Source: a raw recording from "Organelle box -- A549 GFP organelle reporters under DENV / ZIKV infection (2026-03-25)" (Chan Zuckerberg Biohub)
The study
Live A549 human lung adenocarcinoma cells, each well carrying one GFP-tagged organelle marker, were imaged in 3D on a spinning-disk confocal in two uninfected wells, a Dengue-virus well and a Zika-virus well. Filming began a few hours after virus was added to the infected wells; exact time and dose are not given.

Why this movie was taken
It is one field of an uninfected control well (A5), one of 17 uninfected fields with this marker, for comparison with nine Dengue and nine Zika fields. It was not chosen for what it shows and may be uneventful. Left: GFP-tagged G3BP1, a marker for stress granules, as a maximum projection that may not span the cells' whole depth (gamma 0.7, fixed contrast; brightest parts can saturate). Right: label-free phase, one plane, reconstructed from brightfield. 0.353 µm per pixel; fluorescence is reduced in size. Only 4 frames, at 0, 6, 12 and 18 h after the first, so cells can move, divide or detach unseen between frames. There is no correction for bleaching, drift or focus. Fields of one well may overlap and are not independent replicates.

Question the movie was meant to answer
Without virus, how is the G3BP1 signal distributed in the cells, and do it, cell shape or cell number change over 18 h?

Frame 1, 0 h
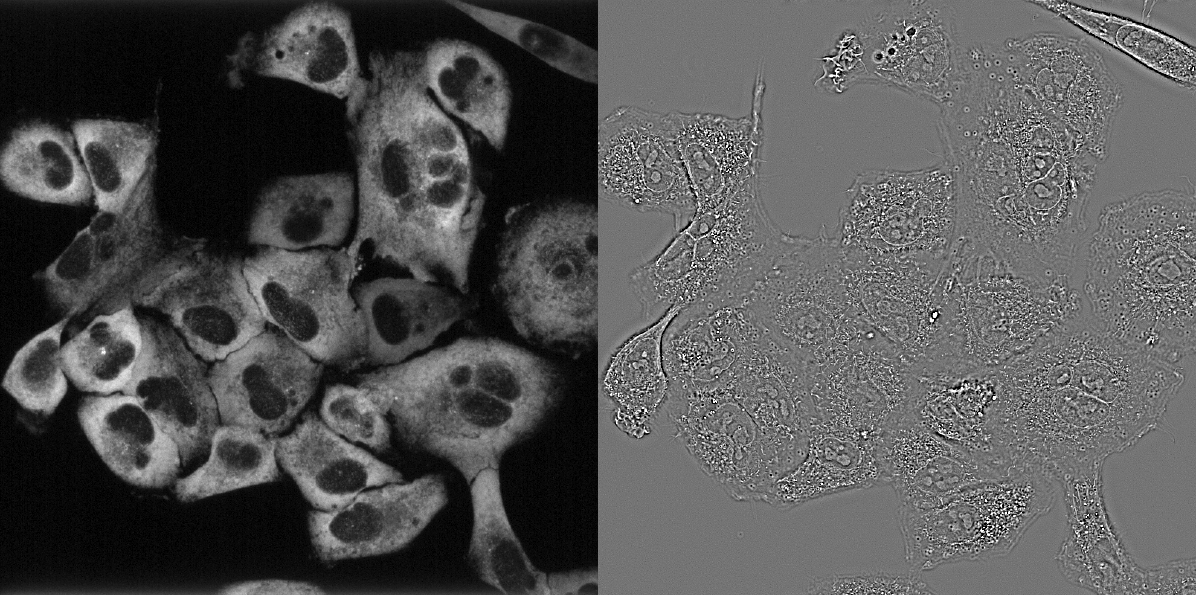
These A549 lung epithelial cells carry GFP-tagged G3BP1, an RNA-binding protein that is known to stay dispersed in the cytoplasm while mRNAs are being translated. When stress stalls initiation, for instance through eIF2α phosphorylation, untranslated mRNA accumulates and G3BP1 condenses with it into stress granules. Dengue and Zika viruses are reported to interfere with this response (PMC6613768), so these uninfected cells show how G3BP1 behaves without virus over 18 h of culture and imaging.

At the start the cells look largely unstressed by this measure: G3BP1 fills the cytoplasm almost evenly and is largely excluded from nuclei, with only sparse, faint specks rather than the many bright cytoplasmic granules of a full stress response. One cell at the left of the island has a brighter spot in the cytoplasm between its two nuclear profiles, which one frame cannot identify. Small round voids probably mark vacuoles or lipid droplets that exclude the protein. Signal differs between neighbours, probably reflecting reporter level and cell thickness.

Most cells adhere in a loose, spread island with open space to grow into. Several have lobed or multiple nuclear profiles, including a large cell with two large and one small, consistent with earlier faulty divisions. A small compact cell beside it has a ring-like G3BP1 pattern and coarse phase texture; it may be rounding, dying or lying on its neighbours.

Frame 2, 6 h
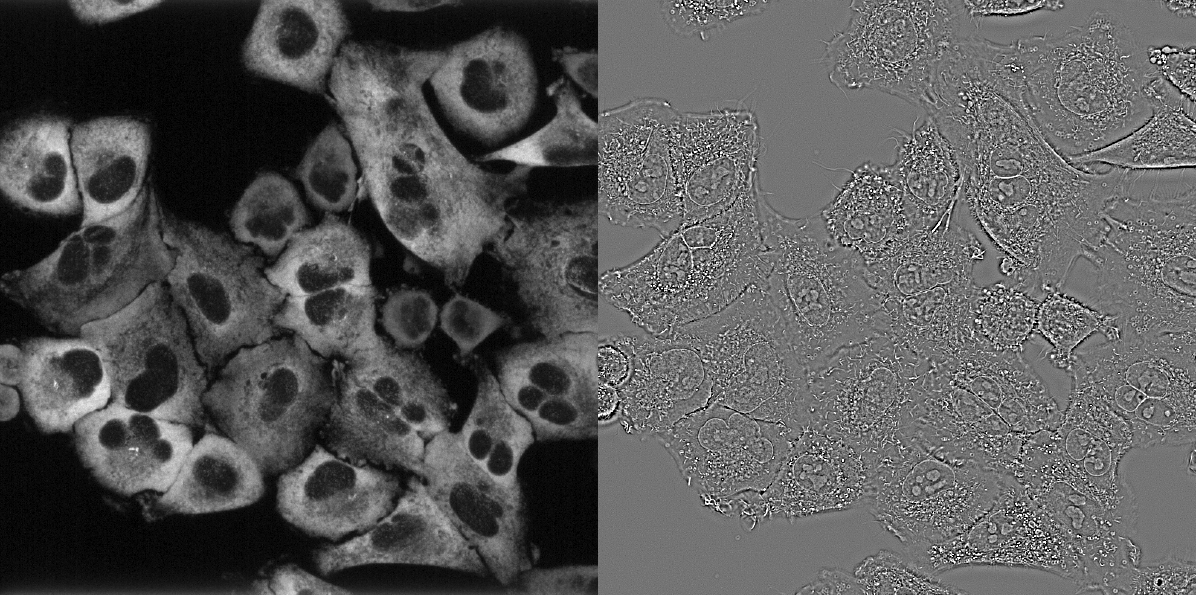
Without virus, the cells keep G3BP1 dispersed through the cytoplasm and mostly out of the nuclei, so six more hours of culture and imaging have not triggered a widespread stress-granule response. A few small bright specks persist beside nuclei. The cell in the earlier spotted cell's place at the island's left now has only a dimmer elongated speck, and the bright cell below it has specks between its nuclear lobes; the gap prevents certain matching.

The cells are dividing. At the left edge two small rounded cells lie pressed together, both without a clear nuclear void, most simply sisters finishing cytokinesis. In the centre, two nuclei facing each other across a straight new border occupy the place of one broad cell with a bilobed nucleus. Two adjacent small, dim cells lie where one similarly dim, wedge-shaped cell sat, and another dim pair replaces the single cell above the island's centre. These three pairs are probably daughters of unseen divisions, since sisters inherit similar reporter levels, though migration could also bring cells together. The long multinucleated cell at the upper right has elongated, and the broad cell to its right has spread to meet it, consistent with lamellipodial crawling. A cell with two large nuclei and one small still resembles the earlier one, suggesting it survives with its abnormal nuclei. The small ring-patterned cell can no longer be identified, leaving its fate open.

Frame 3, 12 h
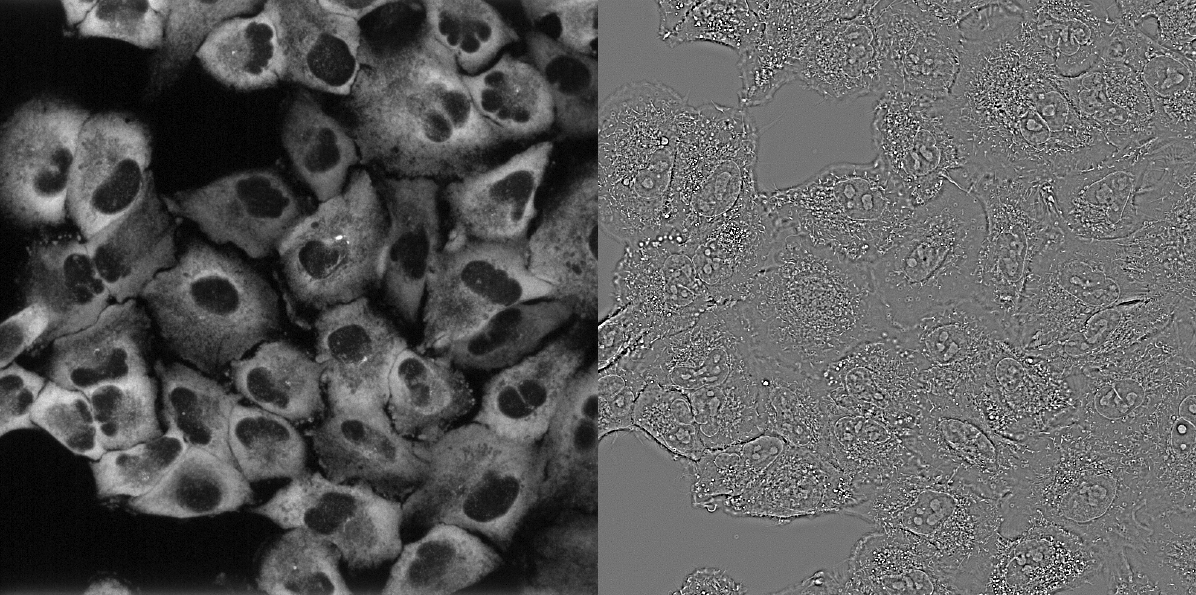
The uninfected culture is still growing and closing ranks, with no general stress-granule response. G3BP1 stays dispersed in the cytoplasm and largely out of the nuclei. The clearest exception is one central cell with a bright focus and smaller specks beside its indented nucleus. A cell below has a fainter focus; by position these two are probably the sisters that shared a straight border at 6 h. A few other cells carry one weaker focus each. Such sparse juxtanuclear foci could be small granules, reporter aggregates or autofluorescent lysosomes; G3BP1 alone cannot decide.

Roughly 30 cell profiles have become about 40, counting those cut by the edges, and cells now occupy much of the centre's open space. Division and migration into view probably both contribute. At the island's left, a border now splits the dim multinucleated cell into two, each with its own lobed nucleus, so that abnormal cell has probably divided. The small dim pair's likely successors are two flatter, elongated dim cells now about twice as far apart, as expected if daughters respread after mitosis, which modestly supports the earlier division reading. The other dim pair has also spread. The long multinucleated cell has probably pulled back and broadened toward the top, letting neighbours fill its place. Lobed and multiple nuclei remain common, so abnormal nuclear shape has not stopped this population expanding.

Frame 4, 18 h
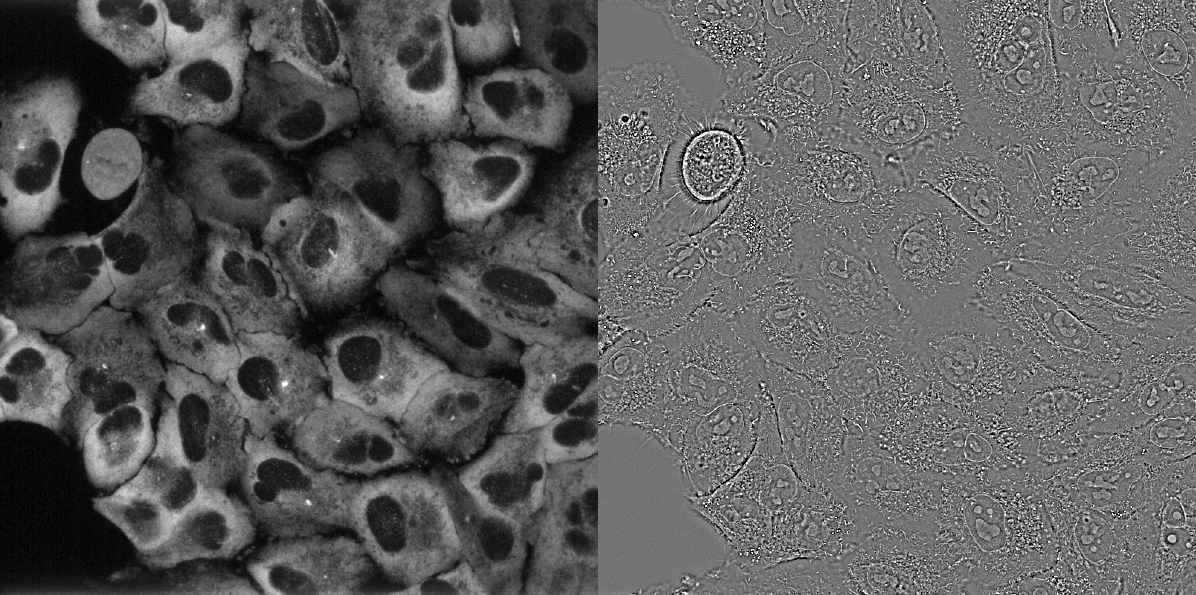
Mitosis is now caught near its midpoint: beside the bright cell at the island's left edge, a cell has rounded up to about 24 µm across and lost its nuclear void. G3BP1 fills it almost evenly except for a faint, irregular dark central bar, most simply chromosomes gathered near metaphase, after nuclear envelope breakdown let cytoplasmic protein mix throughout the cell. Fine radiating retraction fibres in phase suggest it remains anchored while rounding. It is probably the bright cell with one oval nucleus that lay there at 12 h. Below it, the two probable daughters of the dim multinucleated cell stay side by side, both with lobed nuclei, as if the abnormal nuclear shape were passed on.

Neighbours have spread across the upper gap, though the lower-left edge stays open, and the count stays near 40. G3BP1 remains mainly cytoplasmic and dispersed, but more cells now show one or a few bright juxtanuclear foci: foci at least 1.5 times as bright as their surroundings rise from about 9 to 19. Mild stress, slow reporter aggregation or lysosomal autofluorescence could explain this; the fine G3BP1 texture is about as sharp as before, so a focus change is less likely. It is not a general stress-granule response. Thus, across 18 h, the uninfected cells kept growing with G3BP1 largely dispersed.

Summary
G3BP1 binds RNA and stays dispersed in the cytoplasm while translation proceeds. It is known to condense with stalled mRNAs into stress granules when initiation fails. Throughout these four frames the uninfected A549 cells kept most G3BP1 dispersed and out of their interphase nuclei. At 0 h they formed a loose island with sparse, faint specks. By 6 h, two rounded cells pressed together at the edge were probably finishing cytokinesis, three further close pairs suggested unseen divisions, and neighbours had spread and changed shape. By 12 h, division and immigration had probably raised the count to about 40 profiles, from roughly 25 at 0 h and 30 at 6 h, a multinucleated cell had probably divided, and cells had filled much of the central space. At 18 h one cell was rounded in mitosis: its nuclear exclusion zone was gone, G3BP1 filled it, and a dark bar probably marked its chromosomes. By then more cells carried one or a few bright juxtanuclear foci, but none showed the many scattered granules of a full stress response. The population therefore grew and spread without general G3BP1 condensation.

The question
The movie answers it partly. All four frames show G3BP1 diffuse in the cytoplasm and largely excluded from interphase nuclei, with cell-to-cell differences in level. The main change is more bright foci: about 5, 4, 9 and 19 at 0, 6, 12 and 18 h, with identity unresolved. For scale, a Zika field of this dataset ends with about a hundred by a similar count, scattered through the cytoplasm of many cells. Cells crawl, spread and pack together throughout: the area they cover rises from about 55% to 65%, 75% and 83% of the field. Cell profiles rise from roughly 25 at 0 h to about 40 by 12 h and stay near that at 18 h, although movement across the edges prevents a true growth rate. Six-hour gaps would miss transient granules, and one field cannot represent the well.

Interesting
First, juxtanuclear foci become more common. They could be small stress granules, reporter aggregates or autofluorescent lysosomes. I am fairly sure of the increase but unsure of its cause; image sharpness barely changed, so focus is unlikely to explain it. Another field of the same well shows a similar late rise, a field of the second uninfected well little. Staining for TIA-1 and poly(A) RNA, a lysosomal dye, cycloheximide and untagged cells would separate these.

Second, many cells have lobed or multiple nuclei, yet the population expands. Earlier failed cytokinesis or missegregation could explain them. One multinucleated cell is replaced between 6 and 12 h by two cells with lobed nuclei, so such cells probably can divide and pass the defect on, though the division itself was not seen. Imaging a DNA marker every few minutes would follow lineages, with parental A549 cells testing for a reporter effect.

Third, the mitotic cell has only one tiny G3BP1 speck. Translation falls modestly in mitosis (PMC4548207), yet mitotic cells are reported to resist stress-granule assembly (PMC8626422). One unstressed cell, among neighbours that also lack granules, cannot test this. Arsenite given to synchronised mitotic and interphase cells, with translation measured, would.

